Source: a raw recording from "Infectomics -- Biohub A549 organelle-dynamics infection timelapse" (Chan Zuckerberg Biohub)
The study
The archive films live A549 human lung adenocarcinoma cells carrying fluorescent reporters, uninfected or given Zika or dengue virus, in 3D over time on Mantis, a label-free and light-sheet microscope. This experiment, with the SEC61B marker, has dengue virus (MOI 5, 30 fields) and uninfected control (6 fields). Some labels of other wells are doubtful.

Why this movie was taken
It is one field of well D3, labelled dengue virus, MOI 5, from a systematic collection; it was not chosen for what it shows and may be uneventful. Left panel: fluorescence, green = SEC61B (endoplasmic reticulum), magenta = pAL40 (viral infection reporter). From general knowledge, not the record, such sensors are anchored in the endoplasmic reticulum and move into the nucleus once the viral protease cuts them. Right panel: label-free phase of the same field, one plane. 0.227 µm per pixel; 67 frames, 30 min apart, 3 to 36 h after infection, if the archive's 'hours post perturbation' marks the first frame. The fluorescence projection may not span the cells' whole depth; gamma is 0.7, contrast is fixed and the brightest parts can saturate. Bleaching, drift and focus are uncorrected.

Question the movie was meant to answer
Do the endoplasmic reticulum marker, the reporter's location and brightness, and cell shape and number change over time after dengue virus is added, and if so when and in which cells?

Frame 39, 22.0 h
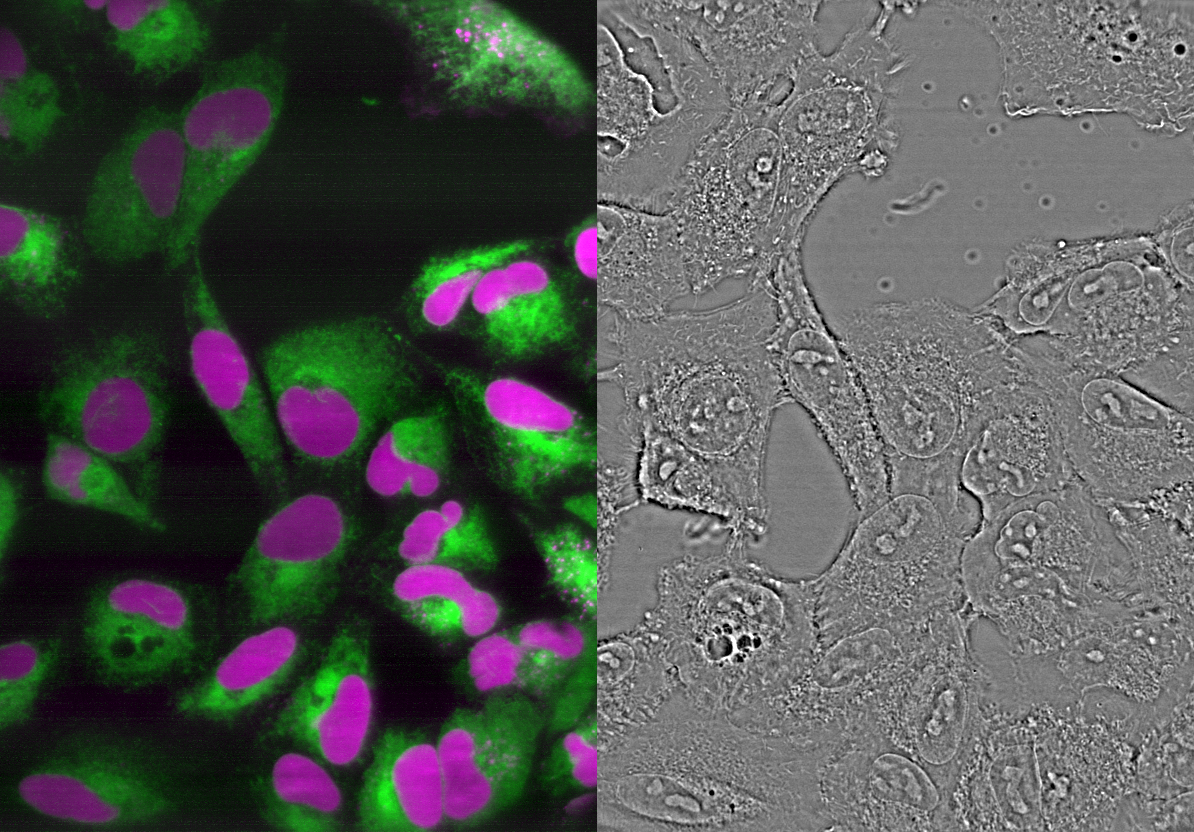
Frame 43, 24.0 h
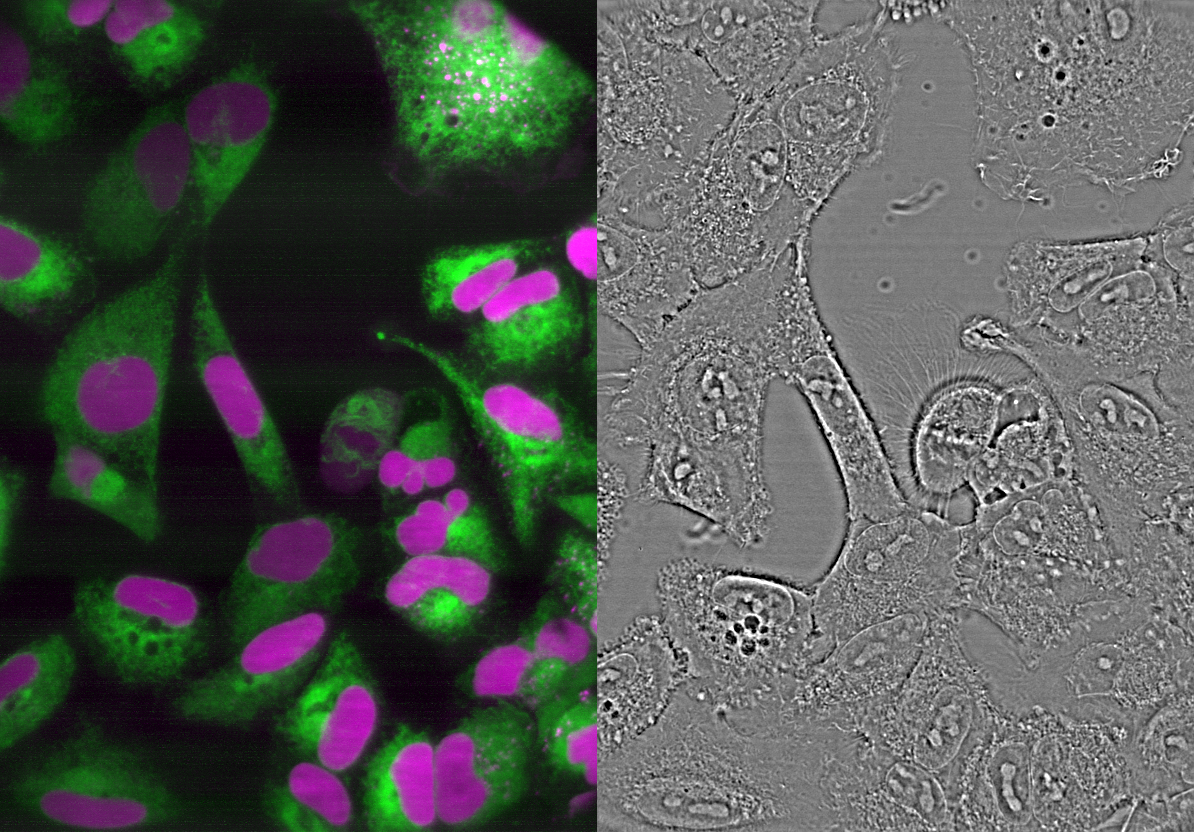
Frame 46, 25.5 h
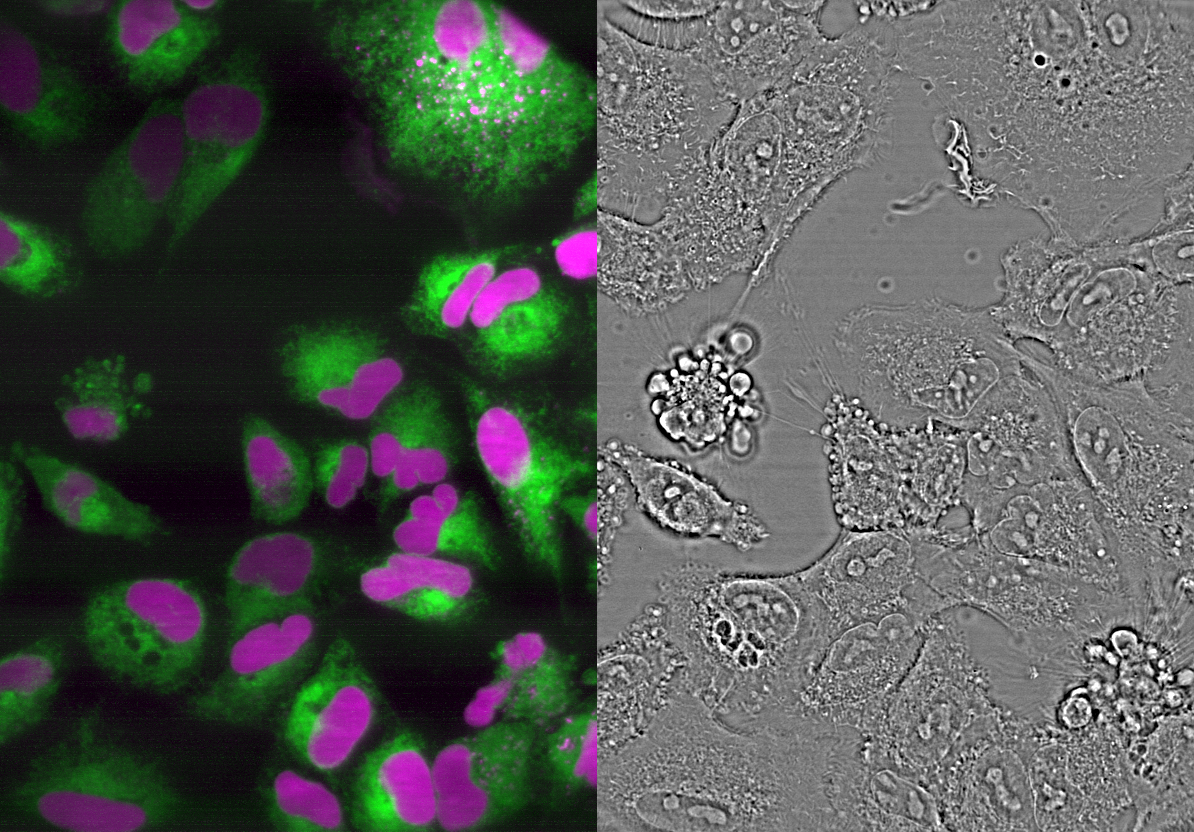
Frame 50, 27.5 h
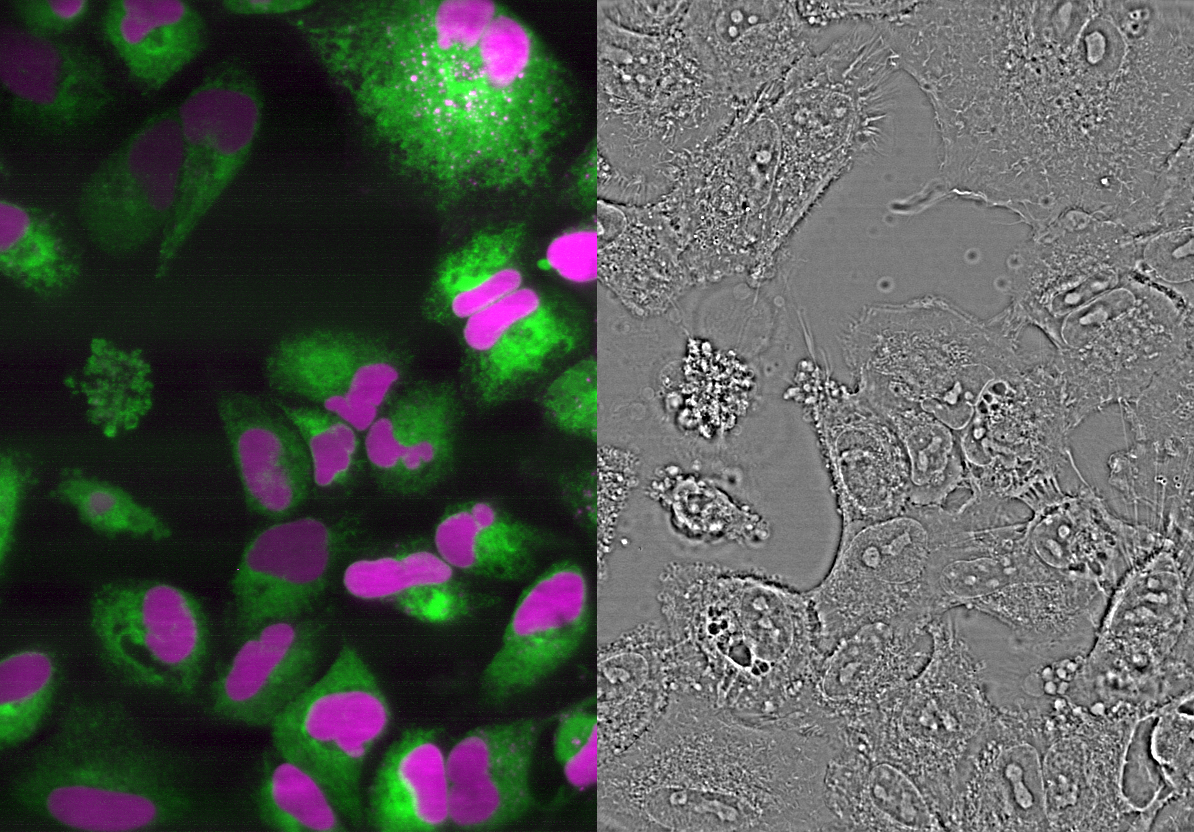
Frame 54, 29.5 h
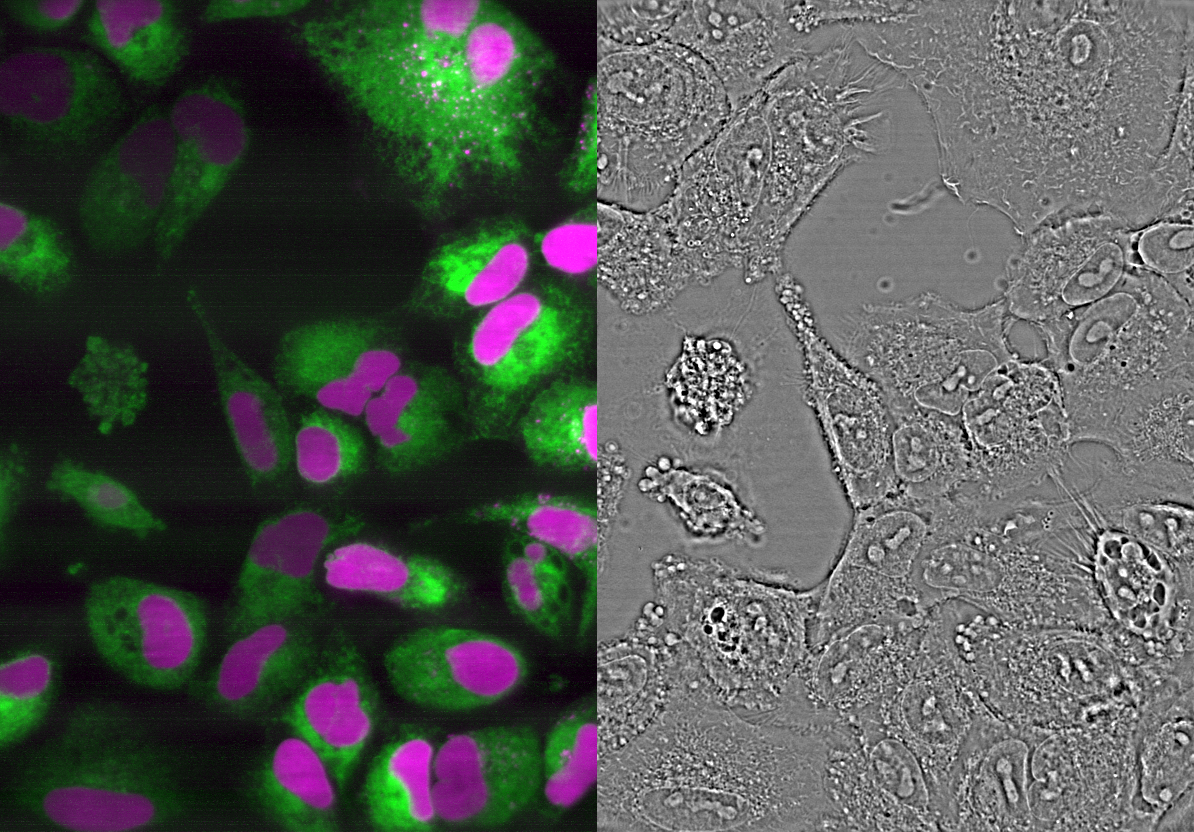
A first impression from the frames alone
SEC61B membranes cross the chromosome region during mitosis, and the daughters are unequal with misshapen nuclei. Seen: at 23.5 h pAL40 has left the nucleus, but the round nuclear territory persists and SEC61B strands cross it. At 24 h the rounded cell has a pAL40-bearing centre still partly crossed by SEC61B. At 24.5 h it is one large and one clearly smaller daughter. By 26.5 to 27.5 h the larger has a notched, lobed nucleus and the smaller an angular, almost square nucleus with a sharp bright rim. Known: ER is normally cleared from mitotic chromosomes, and failure to clear it (for example without REEP3/4) gives abnormal nuclear envelopes. Inference: virus-crowded ER may not clear properly, which could link infection to the lobed daughter nuclei. The earlier notes describe the strands and the lobes but do not connect them. Strands lying above or below the spindle in the projection are the main alternative.

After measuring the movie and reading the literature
Membrane strands cross one nucleus as division starts
In one dengue-exposed lung cell, membrane strands crossed the nucleus just as it opened for division, but half an hour later they were gone from the middle of the lined-up chromosomes, and a cell in a well with no sign of infection showed a smaller membrane star inside its nucleus before dividing.

What is missing comes first. There are no z-slices, no chromatin marker, no sampling faster than 30 min, and no breakdown-stage mitosis from a verified uninfected well. This is one cell. The link from dengue to failed ER clearance to misshapen nuclei therefore cannot be tested properly; what can be measured does not support it.

Seen, in one of one cell caught at this stage: at frame 42 branched SEC61B strands cross the nuclear territory. The bright fraction rises from 0.03 to about 0.42, and stays at 0.37-0.43 when the disc is moved or shrunk. The reporter's nucleus-to-surround ratio falls from 13.6 to 1.4, so the envelope has just opened, a stage at which envelope membrane is expected. A fold enters this nucleus in frames 37-41; that it becomes the strands is inference.

At frame 43 phase shows a plate-like row. Over its central 9 µm SEC61B is 7.9, against 60-81 above and 38 below. On the bright bodies from 3.2 to 11.3 µm along the row it is mostly 5-10. Readings against: 19-45 at the row's ends, and 48-58 where the ridge finder slipped upwards into ER. Clearance is shown for the middle of the row only.

The daughters are unequal, with footprints of about 354 and 140 µm² and a nearly sevenfold difference in projected SEC61B. The larger stays lobed (solidity 0.83-0.91). The smaller loses its square outline and is oval by frame 54, although one later value returns to 0.945.

In D2, labelled dengue but with an uncleaved reporter to 36 h, one cell has a smaller SEC61B star in its nucleus at frame 57 (about 0.17) and gives near-smooth daughters. It may precede breakdown, so it is not a matched control. Lobed daughters also occur in D2. Median solidity is 0.89 there, against 0.92 by pAL40 outline or 0.90 by SEC61B outline in reporter-cleaved cells. The second pass lost half its nuclei, including lobed ones, so a moderate shape effect of infection is not excluded.

Projection could create the apparent crossing: strands on a collapsing envelope above or below the chromosomes would look the same. Phase is a single plane, so its match to the projection at the plate is approximate. Compression and averaging cannot make the branched network, which is absent one frame earlier.

The nearest paper opened, PMC7289584, describes membrane absorption into the ER and its exclusion from the spindle; PMC6634967 describes envelope remnants after breakdown. PMC7773337 shows retained membrane with deformed nuclei. Nothing new is established beyond them. A virus-related delay in clearance remains possible but is a lead resting on one cell.

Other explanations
1. Strands lie above or below the chromosomes, as wrinkled envelope seen in projection: about 50%, compatible with the best explanation. For: the fluorescence is a projection. Against: the same region was dark one frame earlier, so static overlying ER does not suffice; ER moving over the nucleus as the cell rounds could.
2. Dengue-crowded ER fails to clear and deforms daughter nuclei: about 7%. For: this cell's reporter is cleaved, its larger daughter stays lobed, and plate ends and some ridge positions carry ER signal. Against: dark plate centre; D2 lobing; smaller daughter rounds up.
3. Daughter shape set by off-centre division, crowding and a perinuclear ER or centrosome mass in the notch: about 50% as the cause of shape, compatible with the best explanation. For: unequal footprint and ER, notches face bright ER in D2 and D3. Untested by perturbation.
4. Reporter or SEC61B overexpression, or the A549 background, causes folds: about 25%. For: D2 nuclei show deep folds before mitosis. Against: no cells without the reporters to test it.

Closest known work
Nearest opened: PMC7289584 (passages), review: envelope membrane is absorbed into the ER and largely excluded from the spindle, with dynein, LINC and REEP3/4 implicated. Same: the clearance seen between frames 42 and 43. Left as new: nothing established; only the untested possibility of a virus-related delay.
PMC6634967 (opened, passages): envelope remnants persist soon after breakdown in human cells and carry a contractile actomyosin network. Same: remnants early in mitosis. Differs: no virus; intranuclear SEC61B strands not found in the passages read.
PMC7773337 (opened, passages): LAP1 imbalance leaves membrane on metaphase chromatin and gives aberrant nuclei. Same: the phenotype proposed by the first reader. Differs: the plate centre here is ER-poor.
PMC9640912 (opened, passages): reporter of this type with ER marker in dengue infection; no mitosis result in the passages read.
PMC3745822 (REEP3/4) and PMC3971743 (SUN proteins): not available. PMC4350100 (lobulation after YB-1 knockdown) and PMC4554919 (ER partitioning): search openings only.

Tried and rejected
A check strand values used a misplaced disc; redone in checks. A check frames 36 and 38 (main) are contaminated by cytoplasm at the disc edge. Solidity, first pass (pAL40 outlines in D3/D4, SEC61B-dark outlines in D2): medians 0.92 (n = 10) and 0.89 (n = 9) after dropping merged or leaking contours, two D2 seeds without a contour and one repeat cell; two main daughters have uncertain lineage. Same-channel repeat (SEC61B-dark in all): of 12 D3/D4 seeds 5 gave no contour and 1 leaked, leaving 6 with median 0.90 versus 0.89 (n = 9) in D2. The failures include strongly lobed nuclei, and this channel read 0.81 for one nucleus that pAL40 read as 0.91, so neither pass excludes a moderate shape effect of infection. A check's dark-region ratios use a selected minimum and are descriptive.

